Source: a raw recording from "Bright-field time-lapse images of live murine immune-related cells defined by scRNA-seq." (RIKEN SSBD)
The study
The depositors filmed single live mouse cells, then isolated them with an automated cell picker and profiled them by single-cell RNA sequencing, which gave each cell its type. One set covers three cell lines (T cell, leukemia, hematopoietic progenitor), apparently imaged as a mixture (inferred from the file name); another covers primary blood mononuclear cells.

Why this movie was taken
It is one of many recordings in a collection linking label-free images to sequencing-defined type; it was not chosen for any event. This cell was assigned to the leukemia line. Greyscale bright field, Nikon Ti2-E inverted microscope, 20x objective, one focal plane. Brightness is optical contrast and depends on focus; there is no reporter. 30 frames, 1 min apart, 0 to 29 min. The field is a 32 x 32 µm crop, enlarged 4x to 0.08 µm per pixel, with fixed contrast and no frames dropped or averaged. The crop is thought to follow the cell (inferred), so position in the frame is not a reliable measure of travel. Any other cell in view is of unknown type. No treatment or control is recorded; medium, temperature and substrate are unknown.

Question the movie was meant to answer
No specific question is stated; what do the cell's shape, outline and internal texture look like over 29 min, and do they change?

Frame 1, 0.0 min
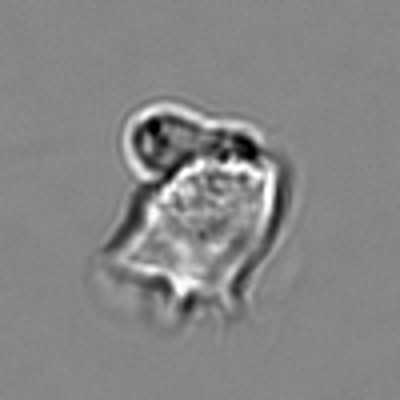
The subject is a single live mouse cell, later assigned by its RNA to the leukemia line. A blood-lineage cell like this has a large nucleus in a thin shell of cytoplasm, wrapped in a membrane backed by cortical actin and myosin. In leukocytes generally, actin assembly pushes out protrusions, while myosin contraction rounds the cell, squeezes out blebs or gathers a rear uropod. With no reporter or recorded treatment, the movie shows only how this machinery, left to itself, shapes outline and texture over 29 minutes.

The cell is already far from round. Its grainy main body, about 11-12 µm across, is drawn out on one side into an angular margin with pointed corners and short spikes, which suggests actin-based protrusions or tethers to the substrate. The opposite side carries a lobed cap, roughly 10 µm long, ending in a rounded knob with dense inclusions. Its contrast is reversed relative to the body, so it probably sits at a different height or is thicker. A very faint line runs outward from the knob for at least 7 µm, perhaps a membrane tether or retraction fibre.

The cap could be a uropod, making this a polarized cell, or a large bleb; an attached small cell or dying fragment is also possible. One frame cannot separate these, nor identify the front. Whether cap and body deform together will help.

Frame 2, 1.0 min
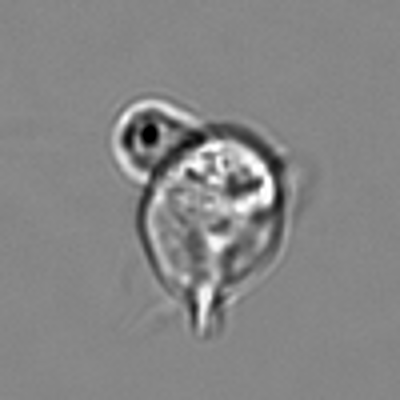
The cell has pulled in its angular margin within a minute, so those corners were short-lived protrusions or weak attachments. The body is now a smooth ovoid, about 11-12 µm wide, tapering to a single stiff-looking spike some 4 µm long. Cortical actomyosin tension probably rounded the cell as actin support for the corners was lost. The spike could be a retraction fibre still holding the substrate, or material gathered into a narrow tail; faint strands beside it hint at other tethers.

The cap, which I treated as one structure, now looks like two. The knob persists at the body's shoulder with a dense inclusion, but the lobed part beside it has gone and the body's rounded edge occupies that place. Coarse, high-contrast patches now lie just inside. The body may have reabsorbed that lobe, favouring a bleb or cell extension there, though rolling or a focus change could also explain it. The knob itself remains unidentified.

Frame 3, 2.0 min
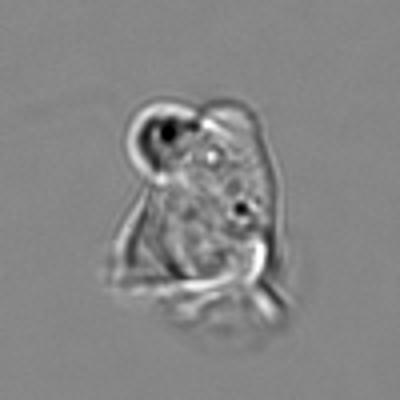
The cell has re-extended on the side that retracted a minute ago. In place of the single spike there is a broad margin with a flared, pointed corner, curved ridges and a faint thin skirt reaching a few micrometres beyond. These look like actin-driven sheets or ruffles, some rising off the substrate. Their return on the same side within a minute suggests a persistent protrusive pole. The earlier spike may therefore have been a folded sheet rather than the retraction fibre I favoured. The cell has also moved: measured against the fixed background it shifted about 7 µm in this minute, mostly sideways toward the flared corner, so this corner may be adhering and pulling.

The body is longer, about 14-15 µm. Its coarse patches have given way to fine grain with discrete granules, perhaps because it flattened, though a height change would do the same.

The knob keeps its dense inclusion but now merges broadly with the body, where a sharp edge had separated them. This favours a part of the cell, a uropod or large bleb, over an attached fragment, although overlap remains possible. Lying opposite the sheets, it fits a rear.

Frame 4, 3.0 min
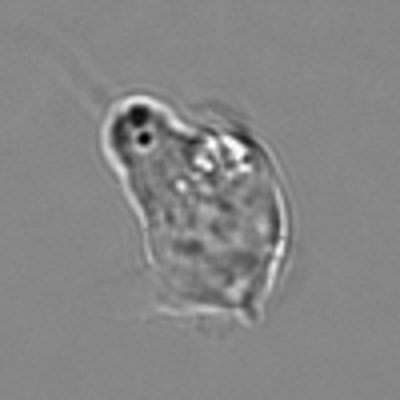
The cell now reads as one polarized body that is moving away from its knob. Against the fixed background it advanced about 5 µm in this minute, toward the sheet-bearing pole, which supports calling that pole the front and the knob a trailing rear. The knob tapers smoothly into the body through a broad neck, strengthening the case for a uropod or similar extension over an attached fragment. In migrating leukocytes, RhoA/ROCK-driven actomyosin contraction near the uropod retracts the rear [PMC7073024], and in migrating T cells endo-lysosomes gather there [PMC13503823]; something similar probably applies here. Faint paired lines run about 9-10 µm outward from the knob. The knob has moved away while their far end stays close to where the line lay a minute earlier, as expected of a retraction fibre or membrane tether held at its outer end.

At the front, the flared corner and most curved ridges have withdrawn, leaving a broad, low-contrast margin with a short spur. The sheets there keep remodelling within a minute.

The knob holds two compact dense inclusions, which could be granules or lipid droplets. The second may have moved in or simply come into focus. Highly refractile patches have reappeared at the shoulder beside the knob, suggesting clustered vesicles or folded membrane, although refocusing could also reveal them.

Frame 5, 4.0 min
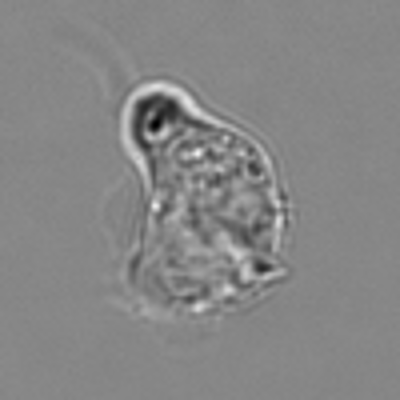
The cell is spreading at its protrusive pole while keeping the narrow knob behind it, which strengthens the picture of a broad, actin-driven front and a contractile, uropod-like rear. The front margin has fanned from roughly 8-9 to 13 µm within a minute, and its spur now points sideways from one corner. Faint arcs beyond the margin and along one flank may be very thin sheets, although out-of-focus edges could look similar. The cell shifted about 4 µm toward that same flank against the fixed background, so the arcs may mark the edge that was leading.

The shoulder beside the knob has smoothed: its outer ripples and refractile patches have given way to small granules. Folded membrane may have been drawn out as the front widened, but a height change could also hide those patches.

The knob now shows one elongated dense inclusion, perhaps the earlier two overlapping or one out of focus. The faint paired lines beyond it persist but have become curved. Their far end has stayed close to the same place while the knob moved, so they look like a slackened tether still held at its outer end more than membrane trailing freely. The front widened straight ahead but the cell travelled sideways, so front and direction of movement do not yet coincide.

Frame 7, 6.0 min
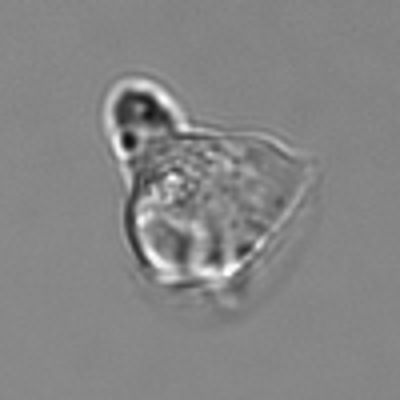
The cell has shifted its spreading to one flank, as if its front were turning while the knob stays behind. At 5 min the front had buckled into a striated sheet and a straight ridge about 4 µm long, probably folded or lifted membrane, and the whole cell had moved about 5 µm, against the fixed background, toward the other flank. By 6 min the ridge had gone and the new flank drew out into a smooth, pointed extension, making the body about 15 µm wide while the cell as a whole travelled only about 2 µm. Its scarcity of granules suggests a thin, actin-filled lamella that excludes organelles. The opposite flank, which had just led, instead bulges smoothly over broad ridges, perhaps where the sheet lost support and was pulled back. One minute cannot show whether this turn will persist.

A sharper notch now sets off the knob from the body, consistent with contraction at the neck, although the widening flank alone could create the angle. Two separate dense inclusions persist through 5 and 6 min, so the single one at 4 min was probably overlap or defocus. The paired lines beyond the knob are no longer visible. The knob had moved toward the place where they ended, so the tether may have shortened, detached or left the focal plane.

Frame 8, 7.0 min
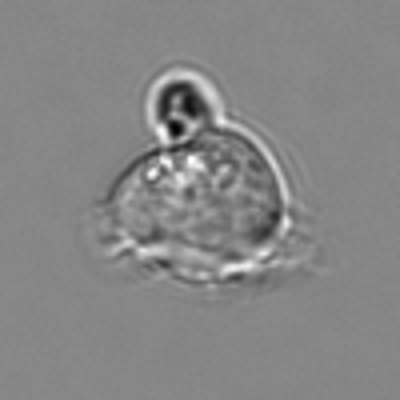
The cell has abandoned the turn toward its flank: the pointed extension is gone within a minute, and the body has rounded into a dome about 14 µm wide. Cortical tension probably pulled the thin lamella back once actin assembly or adhesion there failed. Activity is again opposite the knob, where stacked ridges and faint streaks fan out past both corners. These are probably ruffles or folded sheets, some lifted out of focus, so the original protrusive pole has outlasted the brief excursion.

The knob has become rounder, about 5 µm across, and a dark edge now crosses much of its base, continuing the curve of the body. A tightening actomyosin ring at a uropod neck could do this, but so could a knob tilting over the body. This weakens my claim at 3 min of one continuous cell and reopens an attached fragment or small cell. Both dense inclusions stay inside the knob, while bright, vesicle-like granules gather in the body just beneath it, which still fits an organelle-rich rear.

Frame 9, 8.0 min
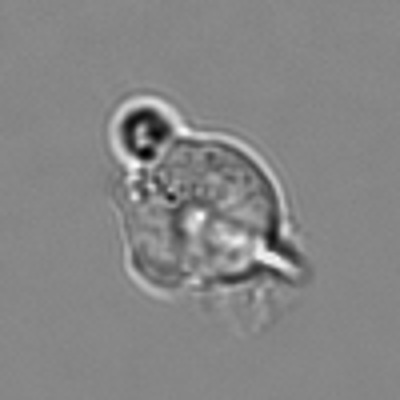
The cell has gathered its wide ruffling front into one narrow ridge, about 4-5 µm long, at one corner, while the other corner has rounded into a smooth lobe. Similar ridges came and went at 1 and 5 min, so this is probably another sheet folding or lifting as adhesion or actin support fails. A dark line runs from the ridge into the body, as if the fold continues over the cell surface, though a crease in the nucleus could look alike. A faint veil beside the ridge suggests some thin lamella remains.

The knob has shifted around the body's edge, so knob and ridge again lie roughly opposite each other: the cell's axis seems to have swung as a unit. Its dense inclusions keep their arrangement, and a cluster of small granules still sits directly beneath it. That shared movement favours an organelle-rich uropod, although an attached particle carried by a rotating cell remains possible. The dark edge across its base has gone, so it probably came from tilt or overlap more than a tightening ring.

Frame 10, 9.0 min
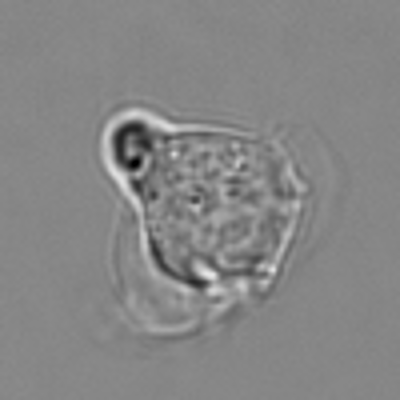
The cell has replaced its folded ridge with broad, clear skirts and moved forward with them. Against the fixed background it advanced about 7 µm in this minute, away from the knob and toward the re-spread side, so this pole now acts as a front. A smooth, rounded lobe about 7 µm wide reaches some 4 µm beyond the granular body, where the rounded corner was, and a fainter arc borders the far flank. Their lack of granules and low contrast suggest thin, actin-filled lamellae, although the lobe's smooth curve could also be a clear bleb. Bright folds between lobe and body suggest that part of the sheet remains buckled.

The knob again blends into the body through straight, sloping shoulders, as if cortical tension stretches membrane between them. This favours one continuous cell over an attached particle. However, the granule cluster beneath it is no longer distinct and granules are scattered through the body, so I overstated a stable organelle-rich rear, unless flattening or a focus change has hidden the cluster.

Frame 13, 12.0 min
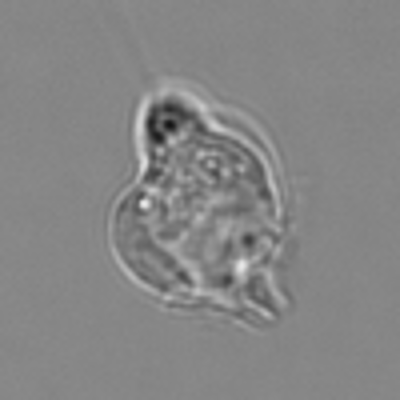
The cell has crawled steadily away from its knob, covering about 18 µm in three minutes, measured against the fixed background. It first split its front, then gave up one branch. By 10 min, granular cytoplasm had entered two protrusions with a concave edge and a faint veil between them, probably competing actin-rich fronts. A minute later the flank branch was drawn back into a smooth curve while the opposite flank spread. By 12 min that flank is a rounded, granule-poor lobe about 4 µm wide, and folded sheet is gathered at the far corner. Competition for actin or membrane, or cortical tension, could make one side yield as another grows.

The ground under the clear lobe seen at 9 min was wholly covered by the granular cell at 10 min. The lobe was therefore probably an advancing edge that cytoplasm filled; this does not decide between lamella and bleb, since a stabilized bleb can be filled too.

The knob stays broadly open to the body throughout and keeps its dense inclusions, which with this travel favours a uropod. From 10 min faint, nearly straight lines again run back from it, at least 6 µm. At 11 and 12 min they lie on the same track within about half a micrometre while the cell moves about 7 µm, so they are probably anchored retraction fibres laid along its path. Small bodies of unknown type pass at 10 and 11 min, the longest about 10 µm, without visible contact.

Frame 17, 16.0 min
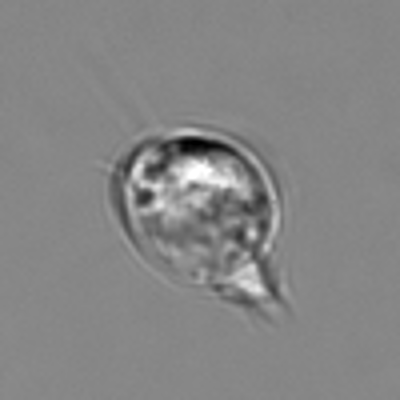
The cell has dismantled its earlier axis, lost its steady advance and contracted into a thicker ovoid, about 12-13 µm across, with one short, folded tail. By 13 min the knob had broadened into a granular cone and the cell had recoiled about 3 µm along its path. At 14 min it advanced about 6 µm again while a folded sheet spread a margin of roughly 20 µm and a blurred fold rose out of focus at the opposite flank. Within a minute that sheet was gone and a granule-poor extension about 10 µm long lay on the knob's side. Most of its ground had been under the cell at 14 min, so it was probably cytoplasm or raised membrane left out as the bulk moved off, rather than a wholly new protrusion. By 16 min it had been withdrawn, and the cell had moved a further 6 µm away from it. Cell area fell by about 40% between 14 and 16 min, which supports a real contraction, probably actomyosin-driven.

The knob's merging makes a separate attached cell unlikely, and also shows I overstated it as a lasting structure. Dark spots near its former site may be its inclusions, but their path is unclear. Straight strands still run outward from that side, so tethers probably outlast the knob.

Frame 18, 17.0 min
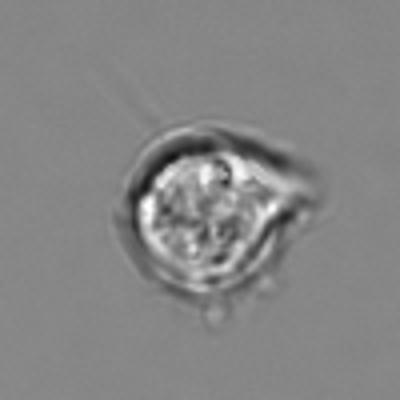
The cell stays contracted and almost stationary, moving under 2 µm against the fixed background, but it has exchanged its folded tail for a smooth, tapered beak about 4 µm long, set roughly 60° further round its edge. Cortical tension probably absorbed the old fold while new actin assembly, or a remaining attachment, drew out the beak. The straight strands opposite keep their place to within about half a micrometre against the same background. They are therefore probably anchored to the substrate, and say little about whether the body itself has turned.

Double contours along the side away from the strands suggest a thin skirt around the thicker, granular body. Small round bodies, about 1-1.5 µm, lie just outside that margin near the former tail. They could be membrane left behind by retraction, small blebs or unrelated particles; their origin was not seen.

Inside, broad patches give way to fine grain and a curved dense structure near the strand-side edge, perhaps a vacuole or the earlier inclusions regrouped. A height change could contribute, so texture alone is a weak guide to how round the cell is.

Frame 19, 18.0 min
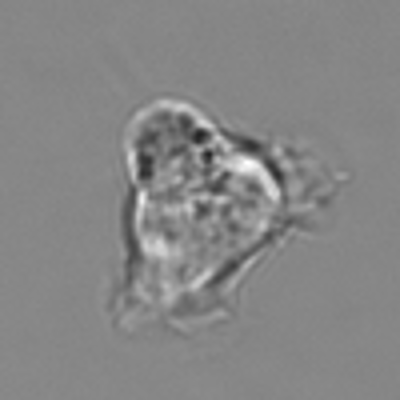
The cell has broken out of its contracted state and re-polarized along roughly its earlier axis, now about 18 µm long. A broad granular lobe, about 7 µm wide, bulges on the strand side, while two thin, wrinkled sheets spread away from it: one reaches 5-6 µm beyond the former beak, the other forms a folded skirt at the far corner. Actin assembly probably drives both sheets, making the beak more likely a gathered protrusion than a passive tether. The nearly straight margin between them suggests cortex pulled taut between two competing fronts.

The curved structure has resolved into two compact dense inclusions beside the lobe, favouring regrouped inclusions over a vacuole, and another dense patch lies at its opposite edge. With the faint strands still running outward there, the rear-like side may keep some organization through contraction, so at 16 min I probably dismissed the axis too completely. The small round bodies are no longer distinct, perhaps covered by the new skirt.

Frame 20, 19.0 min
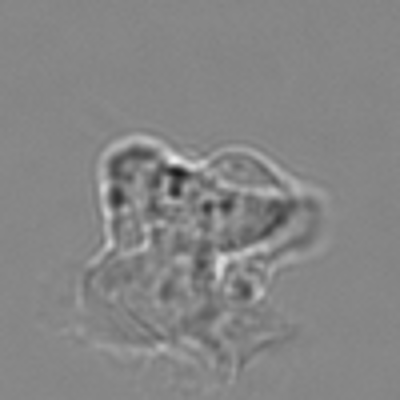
The cell has thrown most of its spreading into the far-corner skirt, which in one minute has become a folded sheet about 17 µm wide, opposite the granular lobe. Fine-grained cytoplasm runs into its base, and angular bright steps mark where the thicker body drops to it. Rapid actin assembly probably drives this, while the ridges suggest parts are buckling or poorly attached. The wrinkled sheet beyond the former beak has been replaced by a smooth, rounded margin, so the two fronts have not grown equally.

Between that margin and the granular lobe, a clear bulge about 6-7 µm wide has appeared. Its smooth arc, few granules and bright inner boundary make it the strongest bleb candidate so far: pressure may have lifted membrane off the cortex. A thin lamella or overlapping fold remains possible.

The lobe keeps dense inclusions at both edges, supporting a rear-like side that outlasts front remodelling. The outward strands are now barely detectable.

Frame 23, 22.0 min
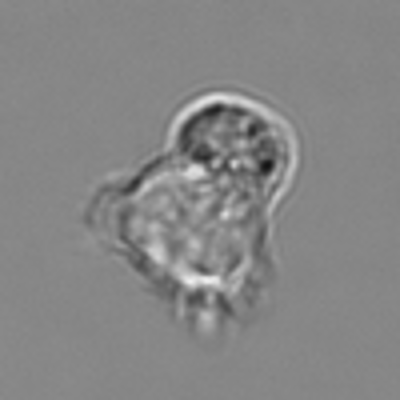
The cell has collapsed its great sheet, almost stopped travelling, and gathered its granular, rear-like side back into a knob, though one about twice as wide as the 5 µm knob of the first minutes. Against the fixed background its net displacement since 19 min is under 2 µm. The sheet was gone within a minute, leaving blurred folds around a rounded, mottled body, probably as adhesion or actin support failed and cortical tension took over. The granular lobe changed more slowly: it merged with the clear bulge into one cap about 13 µm wide, drew in a side tail of roughly 4 µm, and narrowed to about 10 µm by 22 min. Actomyosin contraction at the neck could do this.

Dense inclusions stay in the cap and small vesicle-like granules now line its base, while the body, which probably holds the nucleus, has few. This supports a recurring uropod-like compartment, so at 16 min I read its merging too strongly as loss of organization; but a knob formed while the cell is stalled cannot be called a trailing end on shape alone. The cap's sharper outline suggests it also sits at a different height. Granular cytoplasm replaced the bulge without a visible retraction, so a bleb remains unproven. A short, folded spike opposite the knob marks renewed protrusion or leftover sheet.

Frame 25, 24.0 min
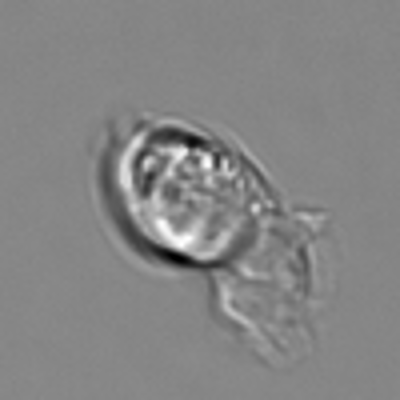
The cell first tightened its rear, then thickened and threw out a new front. By 23 min the knob had narrowed from about 10 to 8-9 µm and vesicle-like granules had thickened into a band at its neck, probably squeezed toward the body by actomyosin contraction. The body looked flat and fine-grained, with faint skirts spreading on one flank.

A minute later the separate knob is gone and the body is a compact ovoid. From the skirted flank, a thin, creased sheet now reaches about 10 µm, its few granules and low contrast fitting an actin-filled lamella more than a bleb. The sharp step at its base suggests the thick body, probably including the nucleus, has not followed.

Granules line one side of the body toward the sheet, while dark patches lie at the opposite end; these may include the old inclusions, but tilt or a height change prevents tracing them. The knob therefore seems a repeatedly remade contractile state more than the lasting compartment I implied at 22 min.

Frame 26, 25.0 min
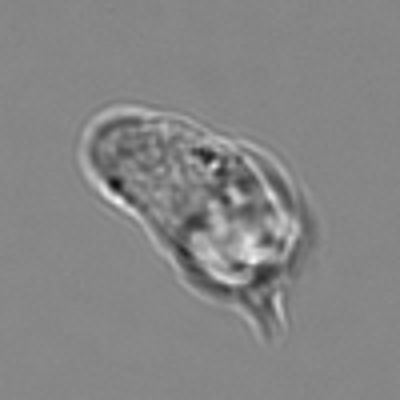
The cell has advanced onto the ground its thin sheet had covered. Against the fixed background it moved about 8 µm in this minute toward the sheet's side, and about two thirds of the sheet's former area now lies under cell. That fits calling the sheet a front at 24 min, with the thick body following over it, although part of the sheet was pulled in as well. The cell is now about 22 µm long including a short forked tail at its leading end. The two creased prongs, some 4-5 µm long, are probably what is left of the sheet, gathered or still tethered.

At the opposite, trailing end, the compact body has opened into a broad, smooth lobe about 7-8 µm wide, filled with fine-grained cytoplasm. One dense inclusion lies at its edge and a cluster lies near its other flank, much as in the granular lobe at 18-19 min. With the direction of travel, this supports a rear-like end that is repeatedly remade. Coarse refractile patches crowd the leading end, perhaps folded membrane, vesicles or simply greater thickness.

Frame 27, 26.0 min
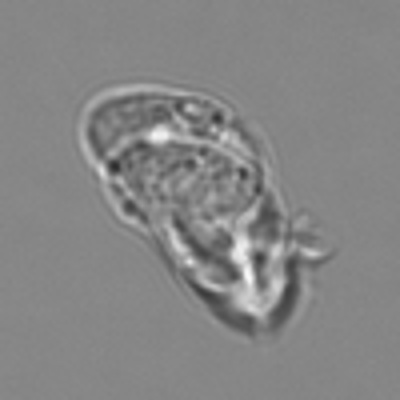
The cell has surged about 11 µm in one minute against the fixed background, its fastest step so far, with the creased, tapering end leading and the smooth cap trailing. It has kept its long axis but sorted itself into three zones: cap, fine-grained middle and creased tip. A sharp curved boundary now crosses what was one continuous lobe, leaving a cap about 4 µm deep and 11-12 µm wide. Below it lies an oval region roughly 12 µm long that could be the nucleus, or the thick cell body, coming into clearer view. The cap holds grain and dense inclusions at one end, so it is not simply a clear bleb. Contraction at its base could be remaking a knob at the rear and driving the body forward, although a step in height could draw the same line. One dense inclusion stays where this boundary meets the flank.

At the leading end, the forked tail has been absorbed or folded in, and long ridges converge on a blunt tip. They favour buckled membrane over the vesicles I also considered at 25 min, as expected if sheet is gathered or overrun while the thick body pushes forward. A new hooked spike, about 3-4 µm long, projects beside it, either fresh protrusion or a leftover fold.

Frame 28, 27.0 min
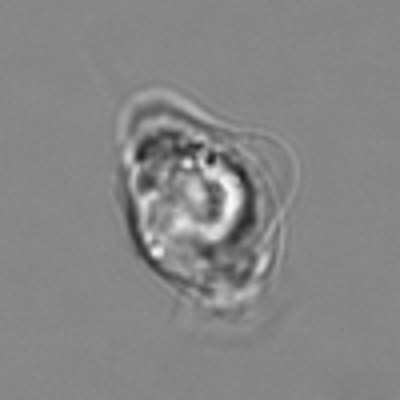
The cell has travelled a further 9 µm or so in the same direction, against the fixed background, while giving up its three-zone, elongated form. It has contracted into a thicker body, shortening from about 23-24 to 19 µm, while spreading a new clear sheet from one flank. Cortical actomyosin tension probably gathered the creased leading end, whose long ridges and hooked spike are gone, leaving a blunt, mottled margin with a faint skirt beyond it. A faint straight strand again runs back from the cap, as trailing tethers did earlier, which fits the cap as the rear.

The flank sheet reaches 3-4 µm past the granular body. Its lack of granules and hair-thin edge favour an actin-filled lamella, and its outline crosses a second contour, suggesting overlapping membrane layers at different heights. A flattened clear bleb remains possible.

The cap has narrowed to a blurred, smooth lobe about 6 µm wide, with dense patches crowded at its base, so its contents were probably drawn toward the body rather than pinched into a knob. A bright crescent, probably the steep edge of the thickened body, replaces the fine-grained oval. Its loss weakens my nuclear reading at 26 min, although a height change could hide a nucleus.

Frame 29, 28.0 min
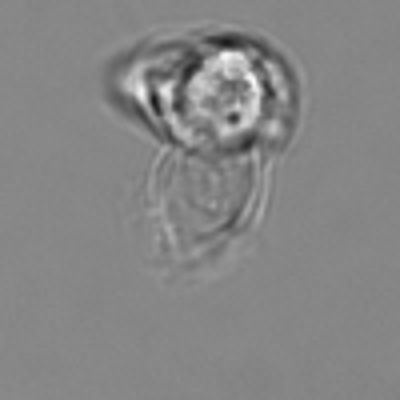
The cell has apparently reversed: within a minute its bulk moved about 9 µm back toward the side where the cap had trailed, leaving a thin, flat sheet behind. The tall, compact mass is about 16 µm wide and 10 µm deep, strongly refractile with blurred edges, probably heaped up by cortical actomyosin contraction. The sheet extends roughly 10 µm from it, with fine grain and only a few small granules. Nested curved ridges along both of its sides suggest folded or overlapping membrane, and a faint fringe lies beyond its tip. Nearly nine tenths of its ground lay under the cell at 27 min. It therefore looks more like flattened cytoplasm or adherent sheet left as the bulk withdrew than a new lamella, although the background match is less certain for this step than for most.

A mottled disc about 6-7 µm across, holding one dense inclusion, now sits inside the thick mass. It could be the dome of the cell or the nucleus beneath it. Beside it, a creased wedge tapers outward, probably gathered membrane. The clear flank sheet from 27 min is no longer recognizable, so it was either brief or remodelled into this one. The layout resembles 24 min, but there the body went on to advance over its sheet; here it has drawn away.

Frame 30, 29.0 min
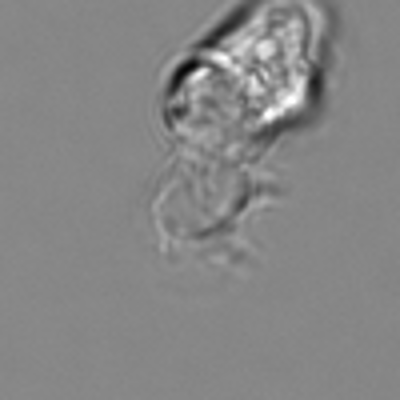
The cell continues its reversal, heaving its bulk away from the thin sheet and stretching into a chain more than 20 µm long that runs beyond the crop. Against the fixed background it moved at least another 5 µm in the new direction, an underestimate because its leading part is cut off. At that far end, a thick, refractile mass packed with vesicle-like granules extends diagonally, while the creased wedge beside it is gone. Cortical contraction probably drove cytoplasm that way, although an actin-driven extension could do the same.

The sheet has shrunk to about 7 µm across behind a waist. Short spurs and a ragged fringe lie where its margin was wider, which suggests retraction around remaining attachments. This further supports cytoplasm left behind, so the granular mass now leads and the sheet trails; whether this new polarity would last cannot be seen.

Between them, a fine-grained, rounded region keeps a dense inclusion at its edge, probably the earlier disc and perhaps nuclear. Across 29 minutes, the cell never settled on one shape, repeatedly spreading, contracting and redistributing its contents as it crawled.

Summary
This leukemia-line cell crawls while its thick, granular body keeps switching between spreading and contraction. Actin assembly probably pushes out the thin sheets, while actomyosin tension probably rounds the body and narrows its neck; neither was labelled. From 0 to 12 min the cell mostly kept one axis, with a knob holding dense inclusions at one end and short-lived ridges, skirts and lobes at the other. Measured against the fixed background, it moved about 31 µm away from the knob side in that time, with sideways detours at 1-5 min and its steadiest run at 8-12 min. The knob merged into the body by 13 min, a folded margin spread to about 20 µm at 14 min, and the cell contracted to a 12-13 µm ovoid by 16 min, losing about 40% of its area. It re-polarized at 18-19 min and remade a broader knob at 22-23 min while almost stalled. From 24 to 27 min it ran about 23 µm, at first over ground its creased sheet had covered. It then apparently reversed, ending at 29 min as a chain over 20 µm long with a thin sheet left behind.

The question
The movie answers the descriptive question clearly for outline but only partly for internal texture. The outline changes throughout, often within a minute: knobbed with a spiky margin at 0 min, fanned toward one flank at 6, ovoid with a folded tail at 16, body plus sheet at 24, and a waisted chain at 29. Internal texture shifts between fine grain, coarse refractile patches, vesicle-like granules and dense inclusions. Some of this probably reflects real redistribution, but thickness and focus also alter contrast in a single plane. The nucleus was never securely identified. Net travel is real: about 63 µm by 27 min, at a mean of 4-5 µm per minute, whereas a rounded cell of the same line shifted only about 0.5 µm per minute. A second polarized cell of the line kept its knob throughout and moved about as fast, so this behaviour is not unique, but three cells cannot show what is typical.

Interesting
1. The cell dissolves an inclusion-bearing knob and later forms another, about 5 µm wide at 0-12 min and 8-10 µm at 22-23 min. The first trailed during net travel, as a uropod would; the second formed during a stall. Confidence is moderate for a rear-like end that recurs and low to moderate for uropod identity, because individual inclusions could not be followed throughout. Myosin, ERM-protein and organelle labels, with mild ROCK inhibition, would test this.

2. Broad sheets vanish within a minute, but not always for the same reason. After 24 min the body advanced onto most of its sheet's ground; at 19-20 min the sheet collapsed with little travel; at 28 min a sheet lay where the body had just been. Confidence is high for the rapid change, moderate for these distinctions and low for the forces behind them. Filming actin and myosin every few seconds in three dimensions, on substrates of differing adhesiveness, would help.

3. Faint strands run back from the knob side at 0-4 min, disappear at 5-9 min, and return at 10-19 min, outlasting the knob. At 11-13 and 16-18 min they hold the same track to within about 1 µm while the cell moves. They are probably anchored retraction fibres marking its path. Confidence is moderate to high that they stay in place, low that they bear tension. Membrane labelling, interference reflection and laser cutting would show whether they attach and pull.

